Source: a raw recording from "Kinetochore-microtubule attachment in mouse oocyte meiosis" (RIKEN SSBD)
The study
The authors ask how the stability of kinetochore-microtubule attachments is controlled in space and time during meiosis I in mouse oocytes, looking at kinases, a phosphatase and BubR1.

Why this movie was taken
It is one of a set of oocytes expressing mEGFP-BubR1, wild type or a mutant (the archive names 3A). Which form this oocyte had is not recorded; the meaning of "CAD" in the file name is unsure. Left panel: confocal fluorescence, a maximum projection of 17 planes 1.5 µm apart; green is mEGFP-BubR1, magenta is H2B-mCherry (chromosomes). Right panel: transmitted light, middle plane only. Field 30 µm, 0.068 µm per pixel. 64 frames, about 15 min apart, from 0 to 943.6 min; 15 are missing and black. The stage at the first frame is not recorded, and no treatment time is given. Jumps of the whole field are probably the microscope re-centring on the chromosomes. Images are smoothed, gamma 0.8, with fixed contrast per channel for this movie, so a weak channel may show mostly background; bleaching is uncorrected. Depth is lost in the projection. The recording was not chosen for what it shows and may be uneventful.

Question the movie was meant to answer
Where is the mEGFP-BubR1 signal over time, and how do the chromosomes behave in the same oocyte?

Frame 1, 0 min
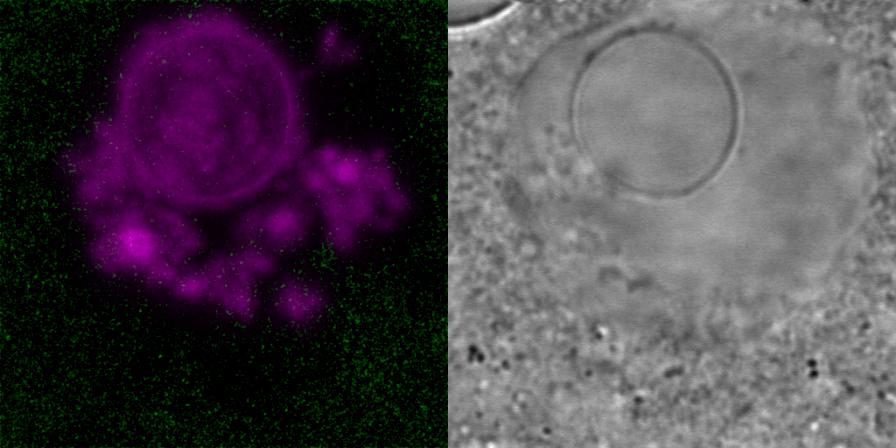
This is a fully grown mouse oocyte still arrested in prophase I, its germinal vesicle intact. In transmitted light the large, smooth nucleus stands clear of the granular cytoplasm and holds one big round nucleolus. H2B-mCherry shows chromatin wrapped around that nucleolus as a rim, with looser, partly condensed masses spread through the nucleoplasm; the brightest clumps are probably heterochromatin such as clustered centromeres. A surrounded nucleolus is, in other work, typical of oocytes competent to resume meiosis.

When arrest ends, Cdk1 activation normally dissolves the envelope, the chromosomes condense into 20 bivalents, and a spindle without centrosomes assembles around them over hours. Kinetochores must exchange early, error-prone attachments for stable ones that pull homologs apart, before anaphase I and polar body extrusion. BubR1 serves the spindle checkpoint and also recruits the phosphatase PP2A-B56, which opposes Aurora kinases and so favours stable attachment. The experiment asks when BubR1 sits at kinetochores while the chromosomes align and segregate.

No kinetochore-like foci of mEGFP-BubR1 are visible. Its speckle is near noise but denser in the cytoplasm than over the nucleus, suggesting that a weak, diffuse pool is kept outside the envelope. Whether this is wild type or mutant cannot be told.

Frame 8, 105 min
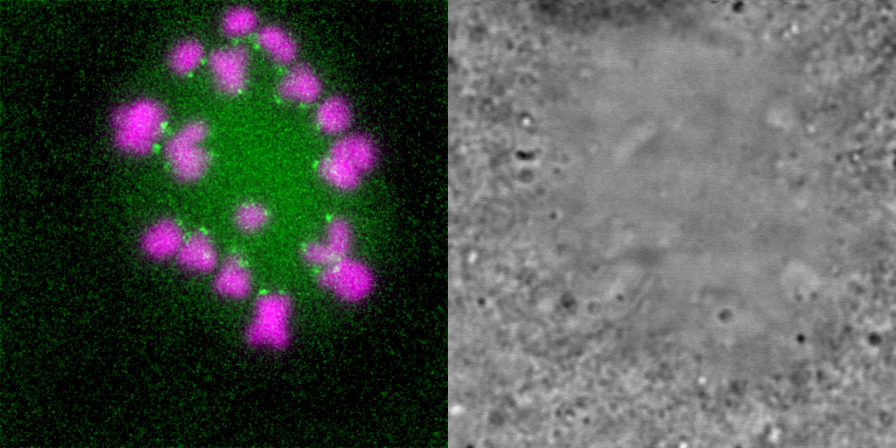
The oocyte has resumed meiosis and entered prometaphase I. The envelope and large nucleolus, still present at 15 min, are gone by 45 min, with breakdown falling in the unrecorded gap between. Chromatin has condensed into compact, brighter bivalents. mEGFP-BubR1 already marks small foci at their edges at 45 min, as expected for kinetochores recruiting it before stable attachment.

The bivalents start as one tangled cluster at 45 min, with the foci gathered on the side facing a faint diffuse BubR1 zone. They have a few outliers at 60 min, open out by 75 min, and by 105 min are largely individualised in a ring. Many kinetochore foci face inward while the chromosome bodies lie outside. Diffuse BubR1 fills the ring, within a granule-poor zone in transmitted light. In other mouse oocytes, chromosomes move along the surface of a spherical spindle and form a prometaphase belt [PMC12457643], and growing microtubules pushing the arms outward probably explain this layout. Without a tubulin marker, the diffuse signal could be spindle-associated BubR1 or a soluble pool where organelles are excluded; continuing synthesis may add to its rise.

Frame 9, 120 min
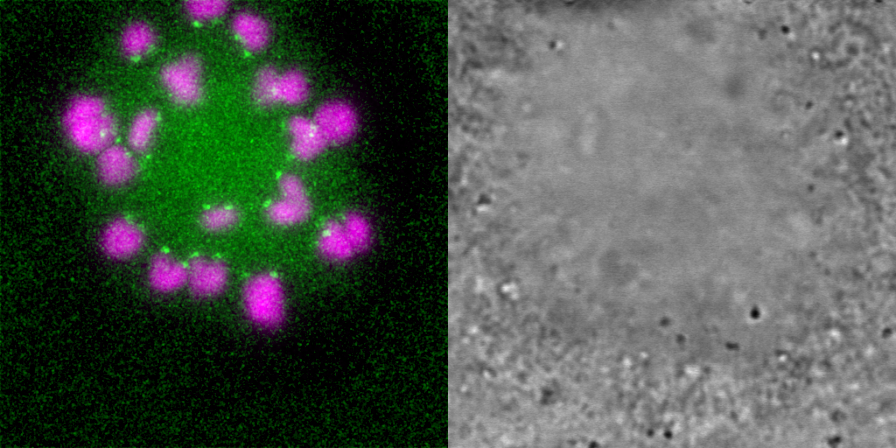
The oocyte stays in early prometaphase I, and its bivalents are spacing out around the ring rather than congressing. The ring is wider and rounder than at 105 min: its short dimension grows from about 17 to 18.5 µm while its long one stays near 23 µm. The lower cluster that was crowded now looks like separate bivalents. Microtubule growth inside, pushing arms outward, would explain this, although tilting of the ring in the projection could account for part of the widening.

mEGFP-BubR1 persists at kinetochores, still mostly on the inward faces. Several bivalents, including the small one inside the ring, now show two foci on the same inner side. If these are the two homologs' kinetochores, they are not yet being pulled to opposite poles, consistent with lateral or unstable attachments. In other mouse oocytes, stable end-on attachment takes hours longer, so retained BubR1 is expected here. The diffuse pool inside the ring is little changed.

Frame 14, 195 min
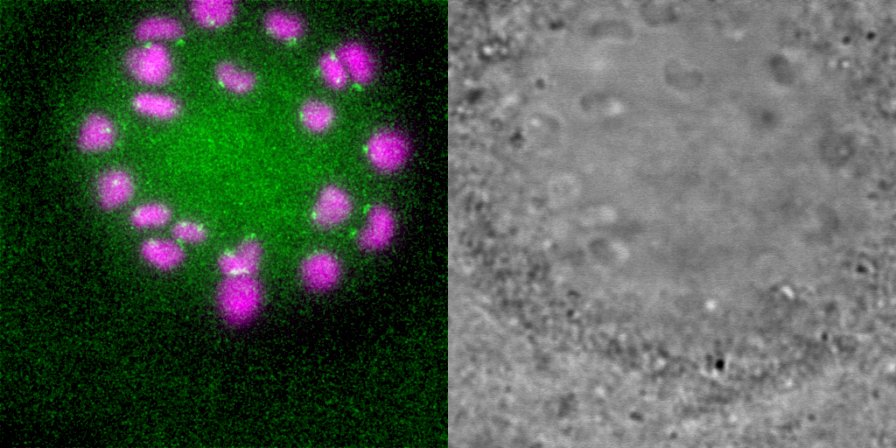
The oocyte remains in prometaphase I. Its bivalents hold a ring that becomes rounder rather than much larger: the long dimension stays near 22-23 µm, while the short one stays near 18.5 µm until 180 min and reaches about 20 µm at 195 min. Several chromosome bodies now show in the middle transmitted-light plane at their fluorescence positions, suggesting that much of the ring lies near one plane, like a prometaphase belt viewed roughly along the spindle axis. Flattening of a tilted ring could therefore contribute to the rounding, alongside outward pushing by microtubules. Bipolarity cannot be judged from this view.

Bivalents still move individually: the V-shaped one and the small inner one travel to the lower rim by 180 min, probably through changing microtubule contacts.

mEGFP-BubR1 stays on kinetochores. Some foci still face inward, but others overlie the bodies or face outward, so orientation looks less uniform, perhaps because bivalents are turning. Between 20 and 40 foci are detectable throughout this interval, with no steady loss and only slightly lower brightness. They stand out a little less largely because the diffuse pool has brightened by about a fifth. Kinetochores thus keep their BubR1, and nothing yet indicates stable attachment.

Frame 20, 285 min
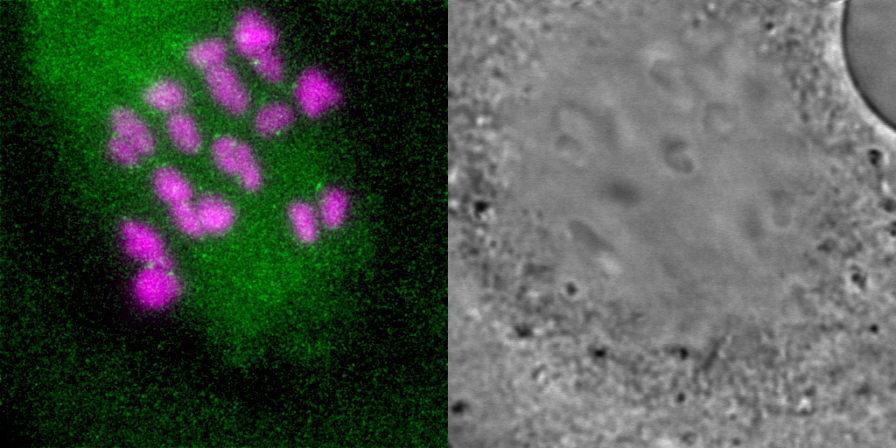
The oocyte appears to have a bipolar spindle now, with its bivalents in a loose, unfinished plate. The ring persists at 210 min, but by 240 min it has narrowed and diffuse BubR1 extends beyond it on two opposite sides. By 270 min the chromosomes form an oblique band between these two zones. This favours the earlier idea of a belt seen end-on: the assembly probably tilted toward side view, while spindle elongation and congression may also have contributed. The two-sided shape fits spindle-associated BubR1, although soluble protein in the organelle-poor zone remains possible.

Many bivalents now lie elongated along the presumed spindle axis, suggesting that homologous kinetochores are being pulled toward opposite poles. Kinetochores lose much of their BubR1 in this interval: detectable foci fall from about 20 at 210 min to about eight at 285 min, and the brightest lose more than half their excess. The diffuse pool beside them dims by only about a tenth, so bleaching alone is an unlikely cause. Maturing attachments would explain the loss, although greater overlap and depth could hide some foci. At 285 min two chromosome bodies lie off the band toward one pole, at least one with clear foci; they are probably still poorly attached. Which bivalents they came from is unclear, and this is not anaphase.

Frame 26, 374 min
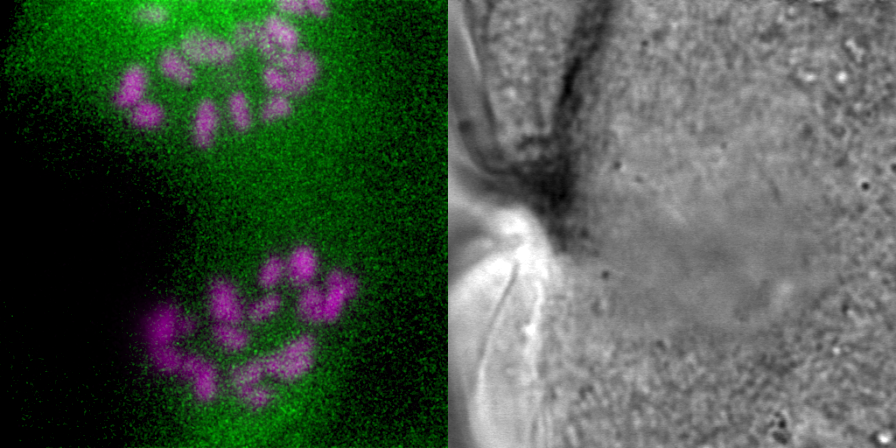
The oocyte has entered anaphase I: its homologous chromosomes have separated into two groups about 17 µm apart, with no obvious chromosome left between them. The change falls between 359 and 374 min, roughly 5 to 6 h after envelope breakdown, implying that APC/C activation and separase cleavage of arm cohesin have occurred.

Until 344 min the bivalents remained an open, tilted belt; the two off-band bodies noted earlier were no longer distinct outliers by 330 min. By 359 min they formed a narrower but still uneven oblique band, so this oocyte segregated without a visibly tight plate.

mEGFP-BubR1 foci were few before anaphase, though one bright focus persisted at 359 min; none is distinct now. This fits checkpoint release, but bleaching and depth limit detection. Diffuse BubR1 still spans the midzone, probably along the spindle remnant or organelle-poor cytoplasm.

The cortex is deeply indented level with the midzone, probably the ingressing cytokinetic furrow. Only one side is visible, so the eventual polar body size remains unclear.

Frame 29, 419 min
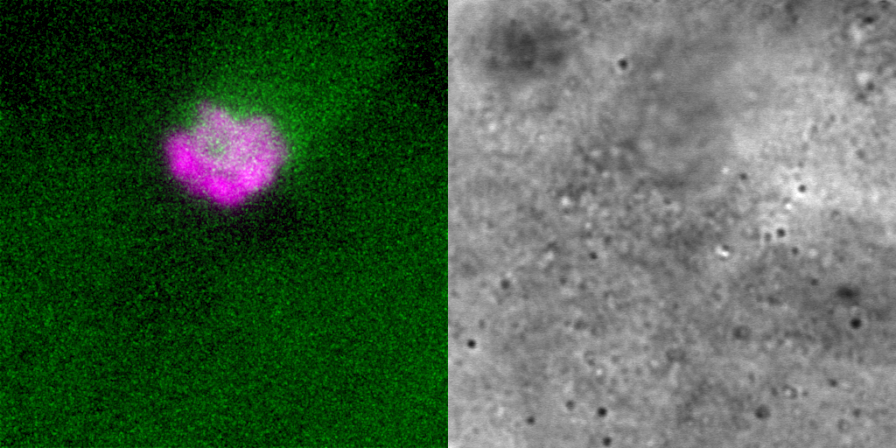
The oocyte has moved from anaphase I into a telophase-like state. The separate chromosomes seen at 374 min are replaced by one compact, lobed chromatin mass about 8 µm across, in which individual chromosomes can no longer be resolved. Such clustering is typical of mouse oocytes between the two divisions, when Cdk1 activity dips. Only one mass is in the field; the other set probably lies outside it after re-centring, although overlap of both sets in projection cannot be excluded. The surrounding granular cytoplasm suggests that this is the set kept by the oocyte. Furrow and polar body are out of view, so completion of cytokinesis is unconfirmed.

mEGFP-BubR1 shows no clear kinetochore foci, but its diffuse signal is strongest over the part of the chromatin that faces a broad, faint zone, possibly the spindle remnant. It is about twice as bright there as over the rest of the mass or in the surroundings, and the cytoplasm on the opposite side is depleted. The spindle-like zone is less bright than at 374 min, whereas the surrounding cytoplasm is brighter. That fits dispersal from the disassembling spindle together with continued synthesis better than degradation or bleaching, although depth differs between the two views.

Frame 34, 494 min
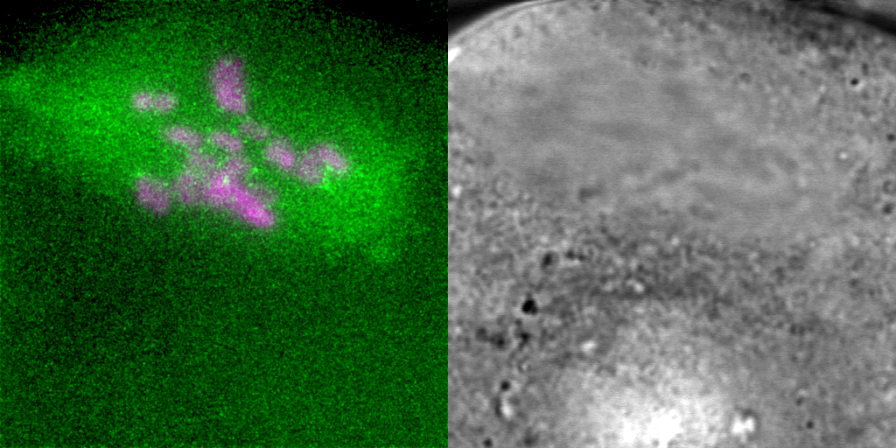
The oocyte has passed directly from its telophase-like state into meiosis II without rebuilding a nucleus in any recorded view. The compact mass of 419 min has opened into separate, condensed chromosomes, scattered over about 14 by 12 µm. This implies that Cdk1 activity has risen again. The set is in prometaphase II: the chromosomes lie at varied angles with no plate, and some look two-lobed, as expected for sister chromatids still joined at their centromeres. Overlap prevents a count of 20.

Diffuse mEGFP-BubR1 is brighter and fills an elongated zone, at least 25 µm long, that extends beyond the chromosomes on both sides. It matches a granule-poor region beneath the cortex, probably a new spindle lying roughly parallel to the surface. Renewed synthesis or a shallower position could explain the brightening.

A few BubR1 foci reappear at chromosomes, including a central spot and a cluster at one outer chromosome, suggesting that some kinetochores are not yet stably attached. The polar body remains out of view.

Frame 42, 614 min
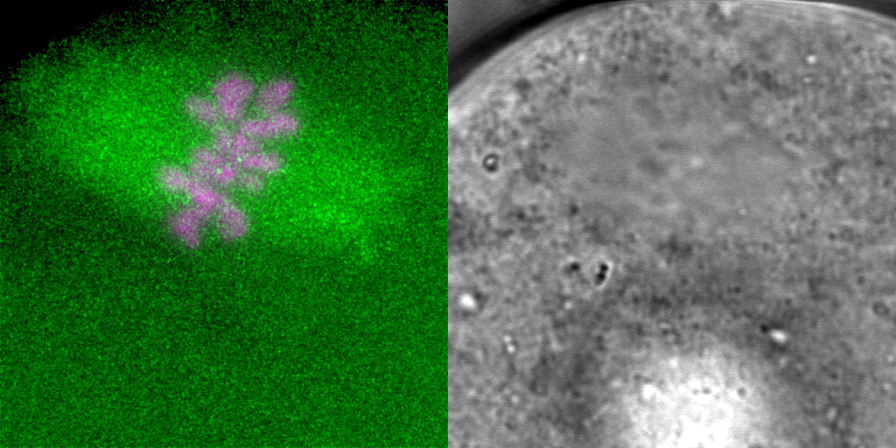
The oocyte is gathering its meiosis II chromosomes toward the middle of the spindle, moving from prometaphase II to a loose, metaphase-like arrangement. Their spread along the spindle axis falls from about 15 to 8 µm, mostly by 509 min as outlying chromosomes come in, while their spread across the spindle stays near 12 µm. This is what congression to an equator would produce; later changes are smaller rearrangements. One chromosome still sits off the band toward a pole at 599 min and is no longer clearly separate at 614 min, so attachments are probably still being adjusted. Arms splay outward from the uneven band.

Diffuse mEGFP-BubR1 occupies two lobes flanking the chromosomes, supporting a bipolar spindle. Its axis swings one way and back as it stays beneath the cortex, through spindle rocking or rotation of the whole oocyte. A few small BubR1 foci remain near the centre, probably at kinetochores with immature attachments, though most chromosomes lack a distinct focus.

Sister chromatids show no segregation. In other mouse oocytes, Emi2 restrains the APC/C at metaphase II; whether this oocyte has reached that arrest is not yet clear.

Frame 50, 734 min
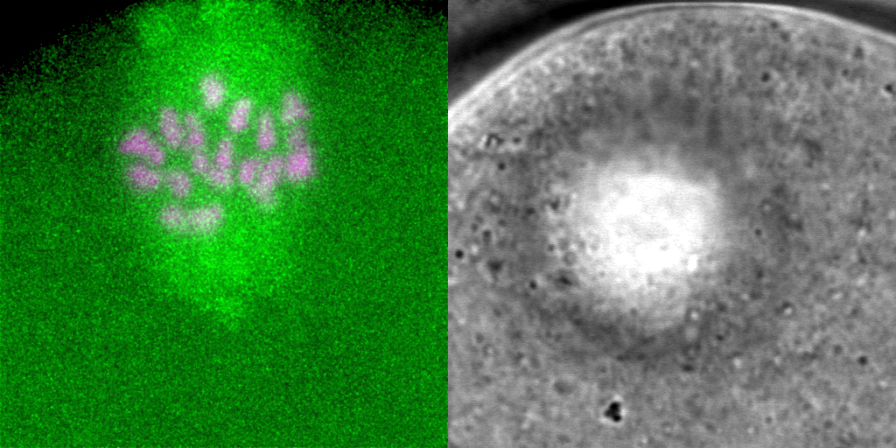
The oocyte is now holding its chromosomes in a metaphase II-like plate while the whole spindle changes orientation. One chromosome lies toward a pole again at 629 min and is no longer distinct by 659 min. The chromosomes look like an open rosette at 659 min, a band about 5 to 6 µm thick across the spindle at 689 min, and a broader, looser set at 734 min. Because the band is about 13 µm long in both later views, the chromosomes probably form a disc that tilts relative to the viewer, rather than dispersing again.

The two diffuse mEGFP-BubR1 lobes turn with the plate, from roughly parallel to the visible cortex to nearly perpendicular. A round refractile body, sharply outlined inside the cytoplasm at 674-689 min, also shifts toward that cortex, favouring rolling of the oocyte, though spindle rotation inside it could contribute. A similar round body lay in the oocyte before anaphase I, so it is probably an injection droplet or vacuole.

No distinct BubR1 foci remain at 734 min. This is consistent with more stable attachments, but human metaphase II oocytes keep BUBR1 on their kinetochores [PMC5347135], so weak foci may simply be lost against the bright diffuse pool. Sister chromatids show no segregation, which fits metaphase II arrest.

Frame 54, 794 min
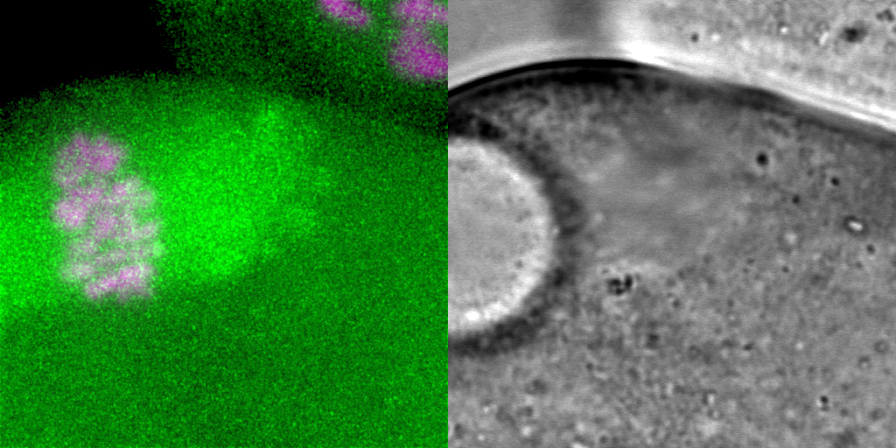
The oocyte remains in a metaphase II-like state, with its chromosomes still held across a bipolar spindle. The open set of 734 min becomes a compact plate about 11 by 7 µm by 794 min. As the two diffuse mEGFP-BubR1 lobes swing from nearly perpendicular to the cortex to roughly parallel, mostly by 779 min, the plate turns with them, so viewing angle probably explains much of the compaction. A change in cortex and surroundings favours rolling of the oocyte, with re-centring contributing.

A separate granular compartment carrying several chromatin bodies and weak BubR1 appears against the oocyte by 779 min. It is probably the first polar body, which would confirm completed meiosis I cytokinesis, although a neighbouring cell cannot be excluded. The refractile body is again sharply outlined within the oocyte's cytoplasm, well apart from this compartment.

No distinct kinetochore foci or sister separation are visible, consistent with mostly stable attachments and continuing arrest.

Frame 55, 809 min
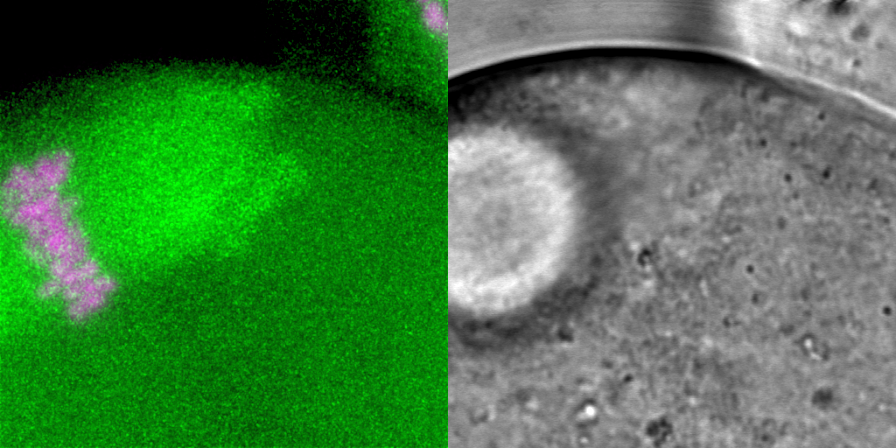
The oocyte is still holding its chromosomes in a metaphase II-like plate, now seen more nearly edge-on as a single band about 4.5 µm thick. The band was about 6 µm thick at 794 min, but its length stays near 11-12 µm, which supports the idea of a tilting disc. Further alignment could have contributed. Less diffuse mEGFP-BubR1 overlaps the chromosomes than before, as expected when the spindle halves no longer lie over or under them.

The visible BubR1 lobe reaches about 14 µm from the plate and ends broadly, perhaps reflecting the wide pole of an acentriolar spindle. The spindle remains beneath the cortex and only slightly inclined to it. The chromosomes, refractile body and probable polar body have shifted relative to one another, so re-centring alone is insufficient; rolling with depth changes, or spindle movement inside the oocyte, is likely.

No distinct kinetochore foci or separating sisters appear, consistent with stable attachments and continuing arrest.

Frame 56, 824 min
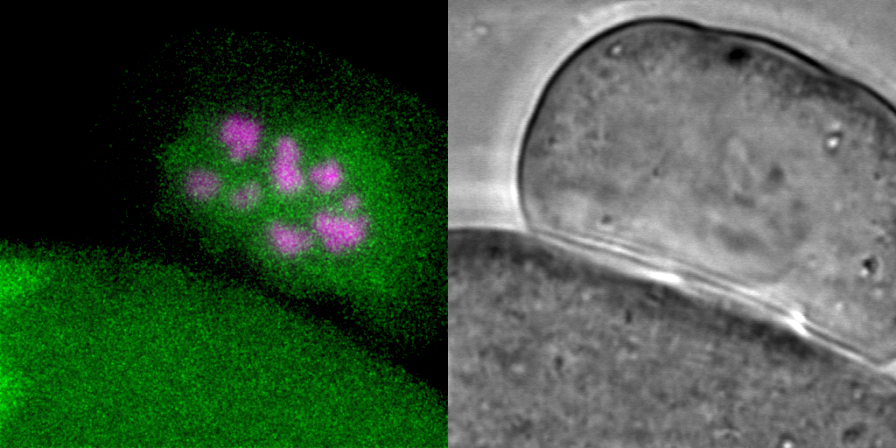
The first polar body now fills much of the view, and its domed shape, over 25 µm wide and flattened against the larger oocyte, makes a neighbouring cell less likely. A distinct boundary separates their cytoplasms, supporting completed meiosis I cytokinesis. Re-centring, probably onto the polar body's own chromatin, explains the abrupt change. It is not a new division, because this compartment and its chromatin were already visible beside the intact meiosis II plate.

The polar body holds about eight or nine condensed chromatin bodies scattered over roughly 12 by 8 µm, with no plate or visible nucleus. Some are probably clumps of several chromosomes. Diffuse mEGFP-BubR1 gathers around them and thins toward the cell edge, perhaps on a disordered spindle remnant or in organelle-poor cytoplasm; no kinetochore foci are distinct.

The oocyte's chromosomes are out of view. Only brighter BubR1 patches at the field edge, probably part of its spindle, remain, so continuing arrest cannot be checked here.

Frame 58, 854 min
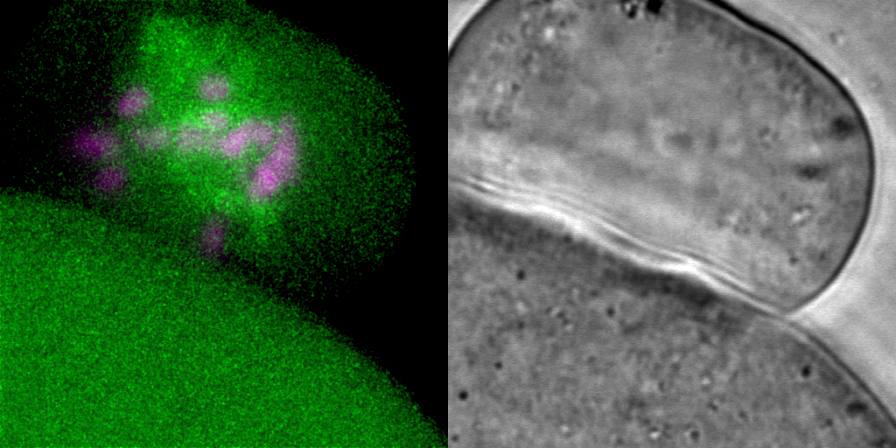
The first polar body's chromatin remains condensed but has been rearranged, with no nucleus forming. The scattered clumps of 824 min are replaced by about ten or eleven bodies: several form a curved, uneven band, while others lie apart, including three near one end and one near the oocyte boundary. The spread is now roughly 15 by 11 µm. Turning of the polar body could resolve clumps and shift their apparent positions, so this is neither clear congression nor sister separation.

Diffuse mEGFP-BubR1 is brighter and more concentrated in an elongated, irregular zone about 17 µm long that crosses the band. The zone brightens by about 40%. The oocyte cytoplasm beside it also brightens, by about 20% at matched distances from its edge, so a change of depth on re-centring probably accounts for part of the increase. The sharper, narrower shape still makes a disordered spindle in the polar body plausible, with chromosomes outside the zone probably poorly attached. Kinetochore foci are not distinct.

The oocyte's own spindle is out of view, so its arrest still cannot be checked.

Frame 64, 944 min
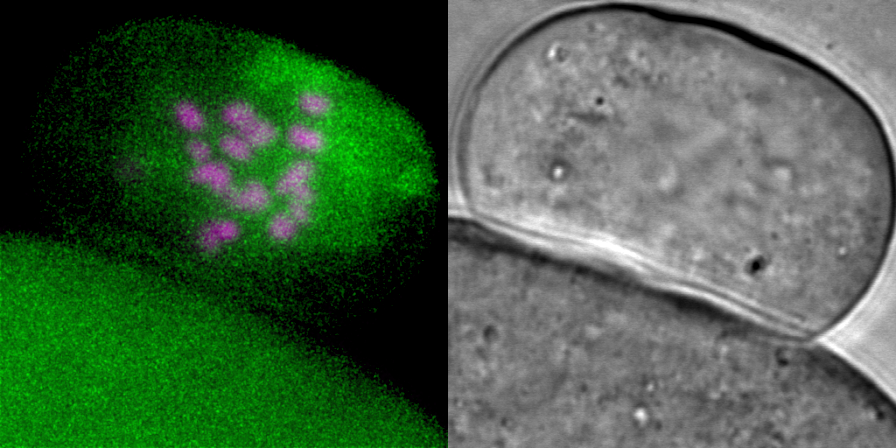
The first polar body remains in an M-phase-like state to the end of the recording, but its chromosomes never form a lasting plate. Its chromatin stays condensed with no visible nucleus. Chromosomes cluster and separate between frames, and one or two lie well apart from 884 to 929 min. By 944 min about a dozen bodies form an open patch roughly 11 µm across, and one faint, blurred body still lies apart, probably an outlier now at the limit of the imaged depth. Unstable microtubule attachments could explain this continual reshuffling, though rolling or cytoplasmic flow may also contribute, since the granules shift too. In human oocytes too, polar body chromosomes sit on a disorganised spindle [PMC5347135].

The diffuse mEGFP-BubR1 zone, which crossed the chromosomes at 854 min, is centred about 3-4 µm to one side of them from 899 min onward. By 929-944 min it is broad and angular, with its brightest parts near the polar body's outer cortex. This fits a displaced, poorly organised spindle holding few chromosomes between its halves, but without a tubulin marker an organelle-poor zone remains possible.

No distinct kinetochore foci or sister separation are visible. The intact outline argues against fragmentation, while the oocyte's own meiosis II spindle stays out of view, leaving its final state unknown.

